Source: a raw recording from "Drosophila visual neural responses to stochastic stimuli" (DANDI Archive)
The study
The authors altered ion channel expression in single cell types of the fly motion-detection circuit to ask how the timing of excitatory and inhibitory inputs relates to the speed tuning of direction-selective T4 (light edges) and T5 (dark edges) cells. T4 receives excitation from Mi1 and Tm3 and inhibition from Mi4 and CT1.

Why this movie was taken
It is one of many recordings and was not chosen for what it shows. By its label it is a genetic control (Tm3 driver, no manipulation; female). The optic lobe of a living fly is imaged by two-photon microscopy (930 nm); T4 and T5 express GCaMP6f, brighter when calcium rises. Left: fluorescence, fixed contrast. Right: dF/F against each pixel's 25th percentile in this clip, -27.4% (black) to +328.3% (white), dim pixels damped. The clip is raw frames 1-780 of 12762, 4 averaged per frame (195 frames, about 0.31 s apart, 0-59.69 s), assuming 13 Hz; a header says 3 Hz. Visual stimuli were used in the session, but those in this clip are not stored. Stripes or uniform flicker are probably stray stimulus light. Frames appear already motion-corrected, which can leave black margins and jumps; bleaching is uncorrected. 1 px smoothing, enlarged 2x; scale not recorded; orientation may be rotated or mirrored.

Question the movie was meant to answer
Where and when, if at all, does the calcium signal of T4 and T5 cells change in this control fly during the session's first minute?

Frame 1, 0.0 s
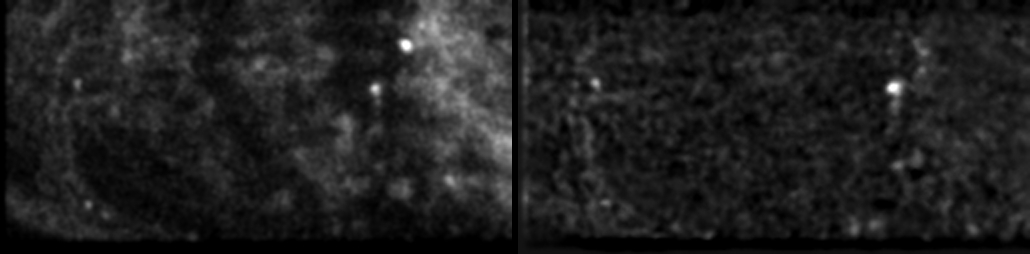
T4 and T5 are the first direction-selective neurons in the fly's motion pathway. From other work, T4 dendrites in the medulla compare excitation from Mi1 and Tm3 with offset, differently timed inhibition from Mi4 and CT1, T5 does the equivalent for dark edges in the lobula, and both send axons into four direction-specific layers of the lobula plate. When an edge moves in a cell's preferred direction, its inputs depolarise it, voltage-gated channels admit calcium, and GCaMP6f brightens. The study alters ion channels in single input types to shift this timing; this control carries the Tm3 driver alone, so its circuit should be unaltered.

At the start most of the T4/T5 population is near its resting calcium level, with almost no dF/F. The dense, even band at one side is probably the layer of T4/T5 cell bodies, which lie in the lobula plate cortex (PMC6797552). The two patchier strips beyond the dark gap are then probably lobula plate neuropil, where the axons end, though the four layers cannot be assigned. One exception is a small punctum in the gap, with a faint tail, far above its own baseline, probably a calcium-loaded varicosity or neurite. An even brighter neighbour shows little dF/F, so its brightness is mostly standing fluorescence. A single frame cannot tell whether the active punctum is rising or falling, or whether a stimulus drove it.

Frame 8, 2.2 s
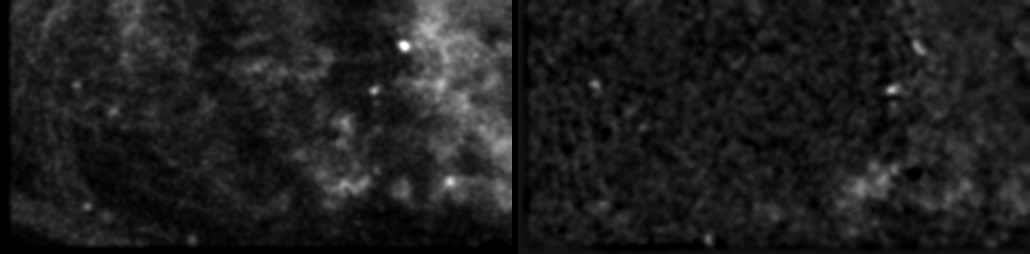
A local group of T4/T5 neurites now raises its calcium while most of the labelled population stays near rest. The patch beside the lower end of the dense band starts to brighten at about 0.6 s, is clear by 1.2 s and stays raised through 2.2 s, outlining an oblique strip of neuropil. GCaMP6f signals usually decay within several hundred milliseconds, so a plateau of about a second suggests continued calcium entry. By 2.2 s, labelled tissue at the lower edge of the dense band is also rising weakly, which could be recruitment of more cells. The tissue shifted only briefly, at 0.3 s, and the strip keeps growing after it settles, which favours calcium over movement. The stray stimulus light is steady over these frames, so a change of screen brightness is an unlikely cause; internal drive is possible.

The punctum in the gap is losing signal: its dF/F falls from about 180% to about 80% by 2.2 s. The decline continues after the tissue has settled, so a sideways shift does not explain it. Calcium is probably clearing from this varicosity, although slow drift out of focus would look similar.

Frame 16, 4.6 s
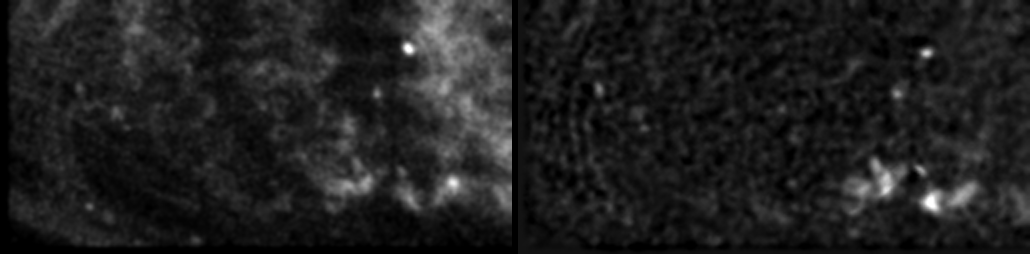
A second group of T4/T5 processes has now joined the first. The weak rise at the lower edge of the dense band at 2.2 s becomes distinct by 3.1 s and strengthens until, by 4.6 s, its brightest part exceeds the original strip, which remains raised. This supports recruitment of more cells, while the rest of the dense band stays near baseline. The lag of a second or more suggests cells with separate inputs. A moving stimulus is an unlikely cause, because the stray stimulus light stays steady here and other control flies of this dataset are mostly quiet at this time; spontaneous or internally driven activity is my guess. The first strip has now been active for about four seconds, far longer than GCaMP6f decay, so calcium entry probably continues under sustained or repeated drive.

Tissue displacement contributes too: the bright punctum beside the band gains dF/F only as it shifts at 4.6 s, and a bright sliver abuts a persistent dark spot between the groups. Both groups were raised before that shift, so it cannot explain their onset, though slow focal drift could still add to it.

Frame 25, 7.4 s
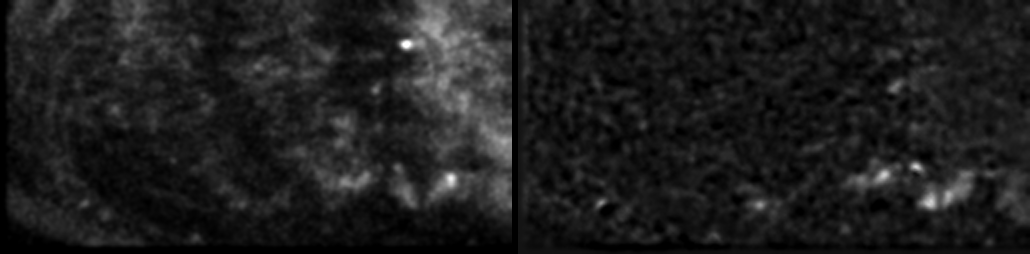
Both active groups of T4/T5 neurites hold their calcium up, but neither is still recruiting strongly. The first strip eases from its 4.6 s level within about a second and then plateaus; the second stays bright through 6.8 s. Their apparent thinning at 7.4 s is probably not calcium clearance: the second group split and dimmed similarly at 4.9 s, again as the tissue shifted, and had recovered by 5.5 s.

A third, weaker patch along the same neuropil margin, farther from the dense band, emerges from about 5.5 s and is clearest at 7.4 s. It may be more T4/T5 processes joining, though its last step coincides with that shift.

Activity lasting over six seconds fits tonic or repeated synaptic drive to a few cells better than a single passing edge. Slow focal drift remains an alternative. The bright punctum loses its dF/F while staying bright, supporting displacement rather than calcium there.

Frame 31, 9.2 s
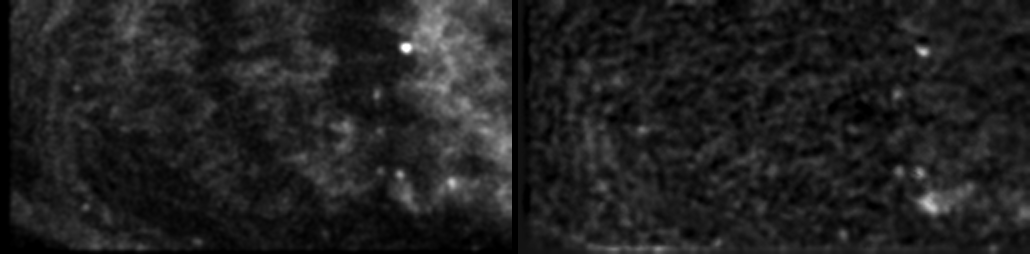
The first group of T4/T5 neurites now returns to near-resting calcium, while the second stays active. The first strip weakens gradually from 7.7 s, is faint by 8.6 s and has largely gone by 8.9 s. The weak third patch along the margin holds to 8.3 s and then fades by 9.2 s. The second group flares briefly at 7.7 s and then eases, but its core is still clearly raised at 9.2 s.

A fall spread over about a second is slower than GCaMP6f decay usually is, so excitatory drive probably waned gradually, or cells in the strip dropped out at different times. The two groups' different offsets suggest separate inputs.

The fly's screen probably begins to brighten at the end of this interval. From about 8.3 s a weak offset of similar size rises even in the dark gap and outside the tissue, as stray stimulus light would, and not as calcium would. The strip's decline starts before this, so the light change cannot have begun it.

The bright punctum regains dF/F as the tissue shifts again at 8.9–9.2 s. Most of the strip's decline precedes that shift, so movement is not its main cause.

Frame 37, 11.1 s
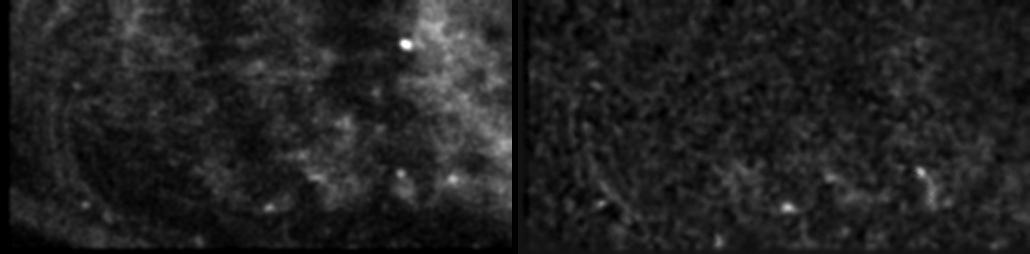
The second group of T4/T5 processes now follows the first back towards rest, as weak activity begins in the strips of neuropil. The second group's diffuse flank fades first, largely by 9.8 s. The core is weak by 10.5 s, leaving a bead with a thin tail at 10.8–11.1 s. Most of the drive that held this patch up has therefore probably ended, about two seconds after the first group's decline. The bead has a dark edge at 10.2–10.5 s as the tissue shifts, so part of its dF/F is displacement.

From about 9.5 s a faint haze, some 20–40% above baseline after allowing for stray light, appears in the lower parts of both neuropil strips. At 11.1 s a small process lights up near the lower tissue margin, at the end of the strip nearer the dense band. The stray stimulus light stepped up between 8.3 and 9.5 s, so these cells are probably beginning to respond to the screen. In other control flies of this dataset, weak activity also appears at the lower end of the strips at about this time. The focal plane looks unchanged, since resting structure matches earlier frames. The dense band stays near baseline.

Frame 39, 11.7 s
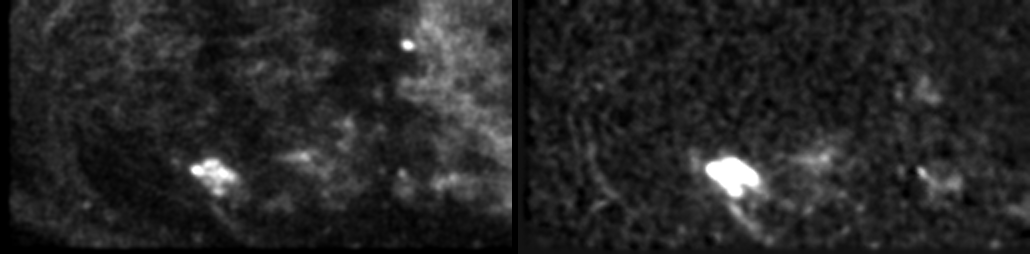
A compact group of T4/T5 terminals in the strip farther from the dense band now loads with calcium far faster and more strongly than anything so far. At 11.4 s a few lobes light up where there was only a faint haze at 11.1 s. By 11.7 s the lobes have merged into a cluster that saturates the dF/F scale, above 328%, and a thin process leading away from it has brightened too. Clustered varicosities joined to one fibre suggest the arbor of one cell or a few neighbours, probably strongly depolarised so that voltage-gated channels open throughout.

The strip nearer the dense band is active as well. Its process at the lower margin peaks at 11.4 s and is fading by 11.7 s, as a patch further along the same strip rises. Calcium therefore appears at matching heights in both strips, both starting near the lower margin. Shared visual input to the same columns would do this, and the stray stimulus light takes a second step up from about 11 s.

A patch beside the bead also rises, and a faint one by the upper band. A change of focus is unlikely, because the bright punctum and the resting texture of inactive tissue hardly change.

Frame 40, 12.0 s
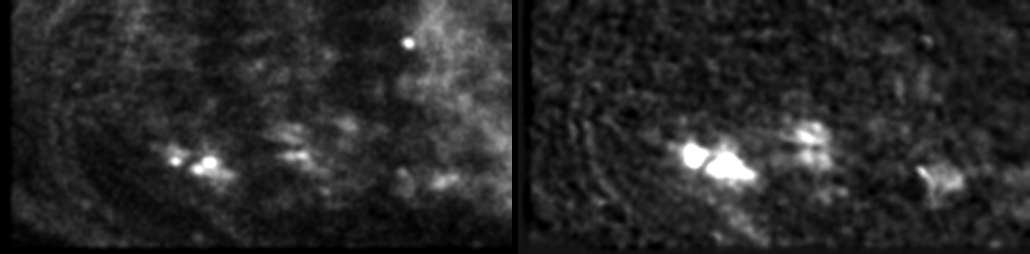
Calcium activity moves on to new T4/T5 terminals in both strips at once. Within one frame (about 0.3 s), a compact patch beside the original cluster, farther from the dense band, goes from faint haze to saturating dF/F. In the strip nearer the band, a weak patch strengthens into two distinct spots. This favours several neighbouring cells over the single arbor I allowed at 11.7 s. The new patches in both strips lie further from the lower tissue margin than the old ones, at nearly the same level. The strips are probably different layers of one retinotopic map, so an edge crossing the fly's view would recruit them together.

The original cluster still saturates the scale, but its lower lobe and thin process dim, as expected if the edge has already left their columns and calcium is clearing. The patch at the lower edge of the dense band, active in the first seconds, flares again: it has about doubled since 11.4 s and peaks here, so these cells probably share the drive. The bright punctum stays put and resting structure is little changed, which makes a depth shift an unlikely cause.

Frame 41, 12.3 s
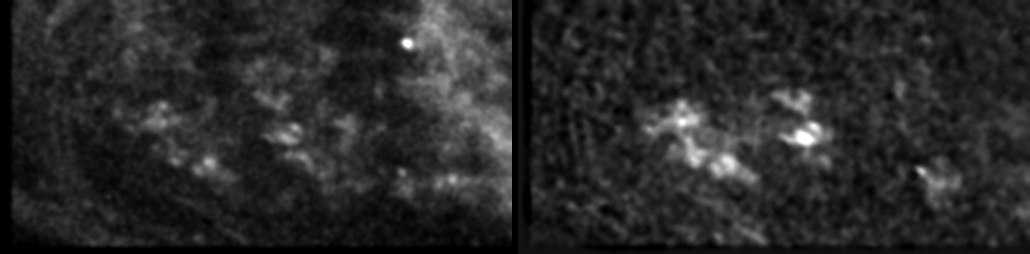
The first T4/T5 terminals to saturate are already losing calcium, while new ones brighten ahead of them. Within one frame (about 0.3 s), the original cluster and its neighbour drop below saturation over most of their area and break into separate lobes, and their fluorescence falls too. Such a quick fall is plausible for GCaMP6f if calcium entry stopped abruptly, unlike the earlier groups' slow decline.

A new patch rises next to the neighbour in the far strip, and another beyond the pair of spots in the strip nearer the dense band. Both lie further from the lower margin than their predecessors, and in the pair the lower spot fades while the upper one stays bright. Activity is thus passing across retinotopic columns in a common direction, at the same pace in both strips, as a moving edge would cause. The stray stimulus light has been rising, so it was probably a bright edge, which would favour T4; this is inference from the light alone.

The patch at the lower edge of the dense band eases as well. Axial movement through tilted processes could mimic such a handover, but inactive tissue keeps its resting structure, so it is unlikely to be the main cause.

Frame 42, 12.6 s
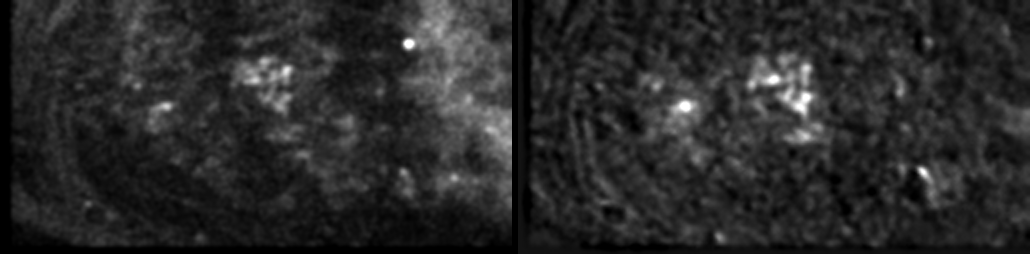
The activity continues to change hands between neighbouring T4/T5 terminals, always in the same direction. In the far strip the original cluster is nearly back to baseline, and one bright varicosity now leads. In the strip nearer the dense band a compact, beaded arbor lights up just beyond the patch that joined at 12.3 s, and the formerly saturating spot below it dims. Raw fluorescence follows the same pattern, so the new signal is not only a dF/F effect. The beads are probably synaptic varicosities of one or a few cells loading together.

This strengthens the idea of drive passing across retinotopic columns, because both strips hand over in step. Each column is active for only two or three frames, roughly 0.6–0.9 s, as expected if an edge crosses a small receptive field and calcium then clears. The tissue is displaced slightly sideways in this frame, which sharpens curved outlines along its margin, but inactive neuropil keeps its resting structure. A depth shift is therefore a weak rival. The dense band, probably cell bodies, stays near rest apart from its lower edge.

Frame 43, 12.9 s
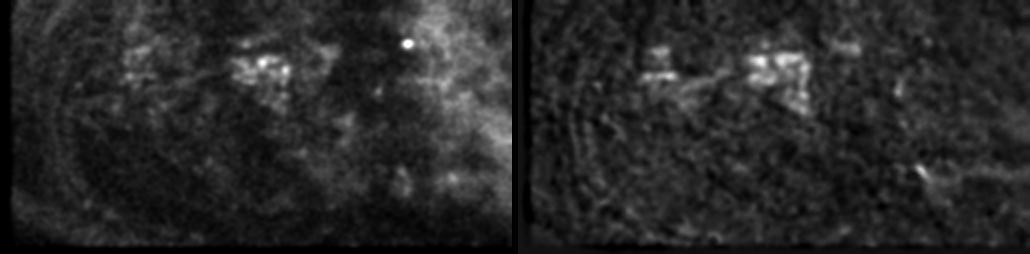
The wave of calcium moves on again in the same direction. The leading varicosity of the far strip and the patch that joined the nearer strip at 12.3 s both drop to near baseline. The beaded arbor loses its brightest lower beads while its opposite edge fills in. Beyond the lost varicosity, two short processes brighten, with a faint fibre running from near them toward the beaded arbor, and a weaker patch appears on the arbor's dense-band side. Active terminals now form a loose row across the neuropil, roughly crosswise to the advance.

Since 11.4 s the front has crossed a little under half of the imaged height in about 1.5 s, at a similar rate in both strips. An edge driving neighbouring retinotopic columns in turn would produce such a row. In two other flies of the same control genotype, whose stray light follows the same cycle, calcium sweeps in the same direction at about 10.5–12.5 s and 12–13.7 s. A stimulus-driven sweep is therefore much the likeliest cause, and a tilted sheet of neurites passing through focus is unlikely. What the stimulus was is not recorded. The dense band stays near rest.

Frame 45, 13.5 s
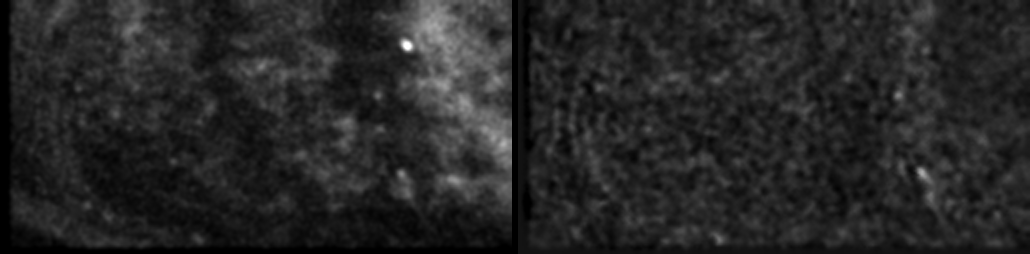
The burst in the neuropil ends here, about two seconds after it began. By 13.2 s the row of active T4/T5 terminals has lost most of its calcium almost together: the far-strip processes and the faint fibre are near baseline, and the beaded arbor keeps one clear varicosity and a weak haze. By 13.5 s those are gone too, and no new patch lights up further along the direction of advance. The stray stimulus light has just reached a plateau, so the screen has probably stopped changing: the edge has finished crossing, or has left the columns imaged here.

The beaded arbor's fall over two frames suits GCaMP6f decay after calcium entry ends. Its dim fluorescence remains in the same place at 13.5 s, and the resting structure is as before, so the neuropil there has not left focus.

Steady light alone does not hold these cells active, which is what motion-selective cells should do. The bead and tail beside the lower band stay raised, outlasting the burst and probably independent of it. The dense band stays near rest.

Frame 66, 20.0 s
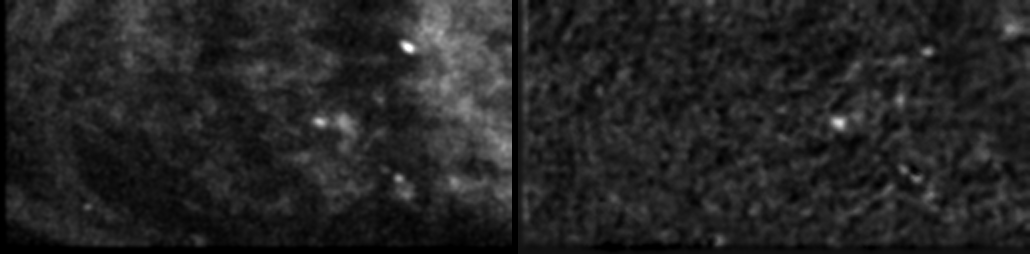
The T4/T5 population stays near rest for about five seconds after the burst, and then a much smaller group loads with calcium. No new arbor lights up through 17.8 s, although the stray stimulus light stays high, so steady brightness gives these cells little drive. At 18.5–18.8 s a compact varicosity brightens strongly in the neuropil strip nearer the dense band, beside a weaker curved process. The process looks fainter in dF/F at 20.0 s, but the tissue moves in that frame and streaks the image, so this need not be clearance. Fluorescence rises there too while the bright punctum and the resting structure barely change, so movement is unlikely to explain the onset. The light does not change at the onset, so this is probably internal or spontaneous drive to one or two cells.

A weak patch also rises at the outer edge of the upper dense band from about 18 s and is raised through 20.0 s, perhaps a cell body filling with calcium.

The lower bead's tail fades by 14.8 s and its dF/F turns patchy, which weakens my reading of sustained calcium there.

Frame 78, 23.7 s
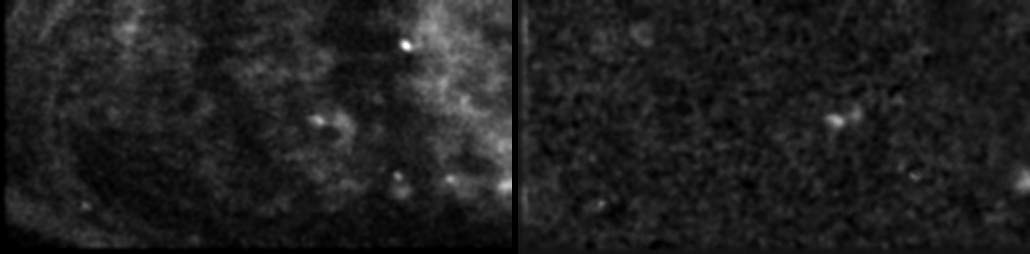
A small T4/T5 process in the nearer neuropil strip holds its calcium up, while two other sites begin to load. The varicosity, raised since about 18.8 s, stays well above baseline through 23.7 s but weakens slowly. Its neighbouring process also remains raised. Nearly five seconds is far longer than GCaMP6f decay, so calcium entry probably continues under weak, repeated drive; resting structure is unchanged, so a lasting focal offset is less likely.

In the lower dense band, a patch at the cut-off edge rises from about 22.2 s and is bright by 23.7 s, in fluorescence as well as dF/F. It could be a cell body or neurite loading, though tissue could also be entering view there. At the same time a faint patch starts to rise in the far strip, near the end opposite the lower margin. The upper-band patch fades more slowly, and is near baseline by about 23 s.

The stray stimulus light falls from about 20.5 s. In two other flies of the same control genotype a second sweep crosses the strips between about 22.5 and 25 s, as the light falls. No sweep appears here by 23.7 s, so these few slow signals are probably not edge responses.

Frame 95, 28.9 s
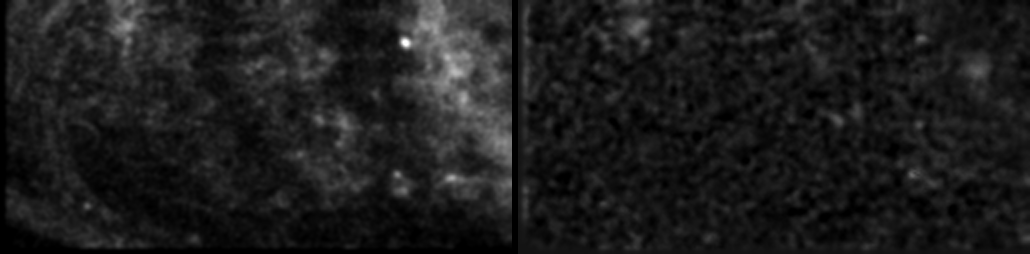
The two earlier sites return towards rest over these five seconds, but a third group of T4/T5 terminals stays active. The patch at the dense band's cut-off edge fades first: it is weak by 24.6 s and near baseline by about 27 s. The varicosity and its neighbouring process decline slowly and unevenly. They are still raised at 26.5 s, weaker by 28.0 s and barely above baseline at 28.9 s, about ten seconds after onset. This is far slower than GCaMP6f decay, so weak repeated calcium entry probably tapered off.

In the far strip, a diffuse patch near the end opposite the lower margin is clear by 24.0 s, stays about 30–40% above rest, and strengthens to over 50% at 28.3–28.9 s. A patch in the upper dense band also rises from about 28.0 s and reaches about 50% by 28.9 s; its rounded, even signal suggests a cell body filling with calcium.

The stray stimulus light has fallen to its low level by about 26 s, and no sweep crossed the strips as it fell. The bright punctum starts to dim gradually from about 26 s, so slow focal drift may contribute to the late rises.

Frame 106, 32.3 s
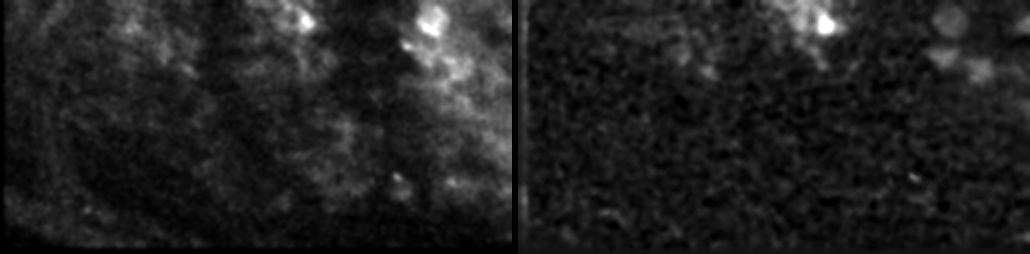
The T4/T5 population becomes active at several sites, in slow, sustained fashion. At the cut-off end of the neuropil strip nearer the dense band, a weak haze gains a distinct varicosity by 30.8 s. This varicosity strengthens through 31.7 s and is near the top of the dF/F scale at 32.3 s, with a beaded process trailing from it. Build-up over more than three seconds fits accumulating calcium entry under continued drive better than one brief event.

The dense-band patch from 28.9 s has kept rising, a neighbour joins by about 31 s, and a rounded structure brightens beyond them from about 30 s. Their rounded, even signals suggest T4/T5 cell bodies loading alongside neurites; whether they belong to the same cells is a guess. The far strip's patch persists, with weaker spots beside it. The stray stimulus light is still low when these rises begin, so a change on the screen probably did not start them.

The bright punctum has dimmed by about a quarter since 26 s, so some slow focal drift is likely. It dips further at 32.3 s only as that frame smears, and the abrupt depth change this might suggest has little other support.

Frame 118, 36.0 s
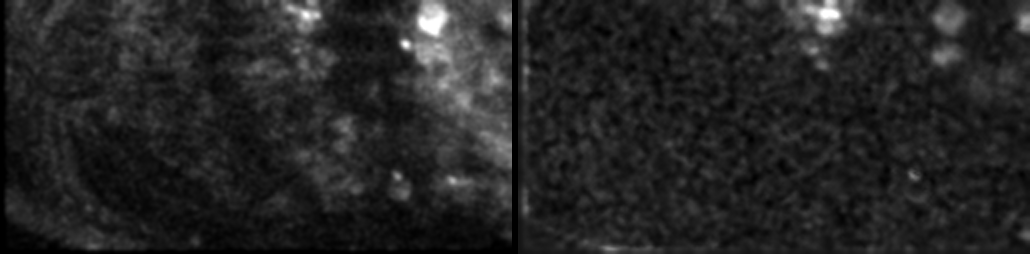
A few T4/T5 processes at the cut-off edge of the nearer strip reach peak calcium and then begin to ease. The varicosity peaks at about 33.5 s, falls by about a third by 36.0 s and breaks into lobes. The haze beside it also fades, while two beads of its process remain raised. Unequal decline along one neurite, or separate cells losing drive at different times, could explain this. The far strip's patch and spots are gone by about 34.5 s.

In the dense band, the rounded structure and the patch below it peak at about 33.5–34.2 s, in step with the varicosity, while the first patch declines from 32.9 s. Smooth, even signals of this size are probably cell bodies. The bright punctum stays about a quarter below its early level, so a small focal offset persists, but it does not follow these rises and falls.

The stray stimulus light climbs again from about 33 s. At 35.1 s the small process at the lower tissue margin, which led the burst at 11.1 s, brightens briefly and weakly. In other control flies a sweep crosses the strips at about 33–36.5 s, in the reverse direction; no clear sweep appears here.

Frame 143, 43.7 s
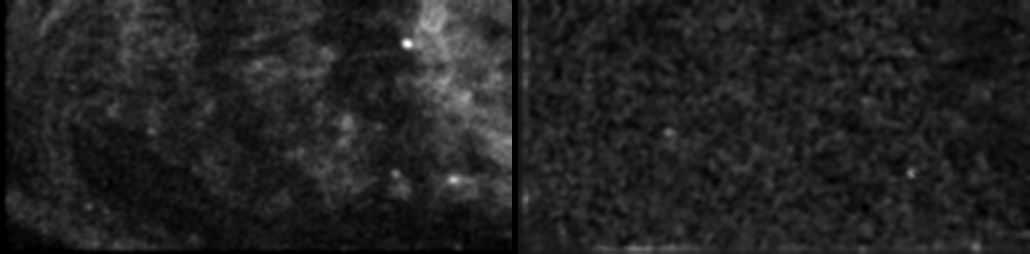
The T4/T5 population returns to near-resting calcium over about five seconds. At the cut-off edge of the nearer strip, the varicosity is smaller by 37.2 s, reduced to a thin streak by 40.0 s and almost gone by 41.2 s. Its trailing beads fade earlier, by about 40.0 s. The decline is much slower than GCaMP6f decay, so calcium drive probably tapered off rather than stopping abruptly.

The dense-band patch and rounded structure, probably cell bodies, fade over the same period and are close to baseline by 41.2 s. The bright punctum stays at its reduced level throughout, so a return to the earlier focus cannot explain these losses. Calcium falling together in cell bodies and neurites is now the likelier reading, though slow drift cannot be excluded.

The stray stimulus light reaches its high plateau at about 37.5 s and stays there, and the strips are otherwise silent, as after the first brightening. From 41.2 s the population is quiet. A faint spot in the far strip at 43.7 s is too brief to interpret, and the dark-edged bead beside the lower band still suggests displacement.

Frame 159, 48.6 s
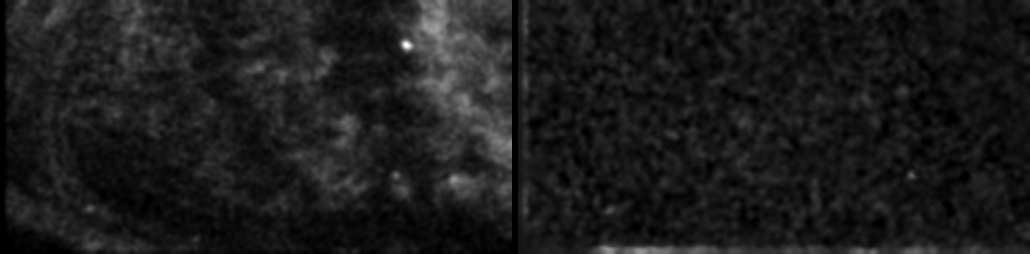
The T4/T5 population stays near resting calcium through 48.6 s, extending the quiet period that began at 41.2 s to more than seven seconds. No arbor in the neuropil strips or cell body in the dense band brightens clearly. The cells keep their resting GCaMP6f fluorescence and the resting structure is stable, so the silence is unlikely to come from losing the tissue from view.

The stray stimulus light falls from about 44 s onward, so the screen is probably darkening. In other control flies of this dataset a sweep crosses the strips at about 46–48.5 s, in the reverse direction of the first. None appears here, so any edge probably misses the preferred directions or columns of the cells in this plane, or drives them too weakly to see.

The faint spot seen at 43.7 s stays weakly raised, flickering at about 40–60% above rest, until 48.3 s, and is faint at 48.6 s. I called it too brief to interpret; its persistence makes a real punctum more likely than noise. It could be one varicosity with small, repeated calcium entry, or a fine process drifting in focus. The bead beside the lower band still flickers weakly, and remains ambiguous.

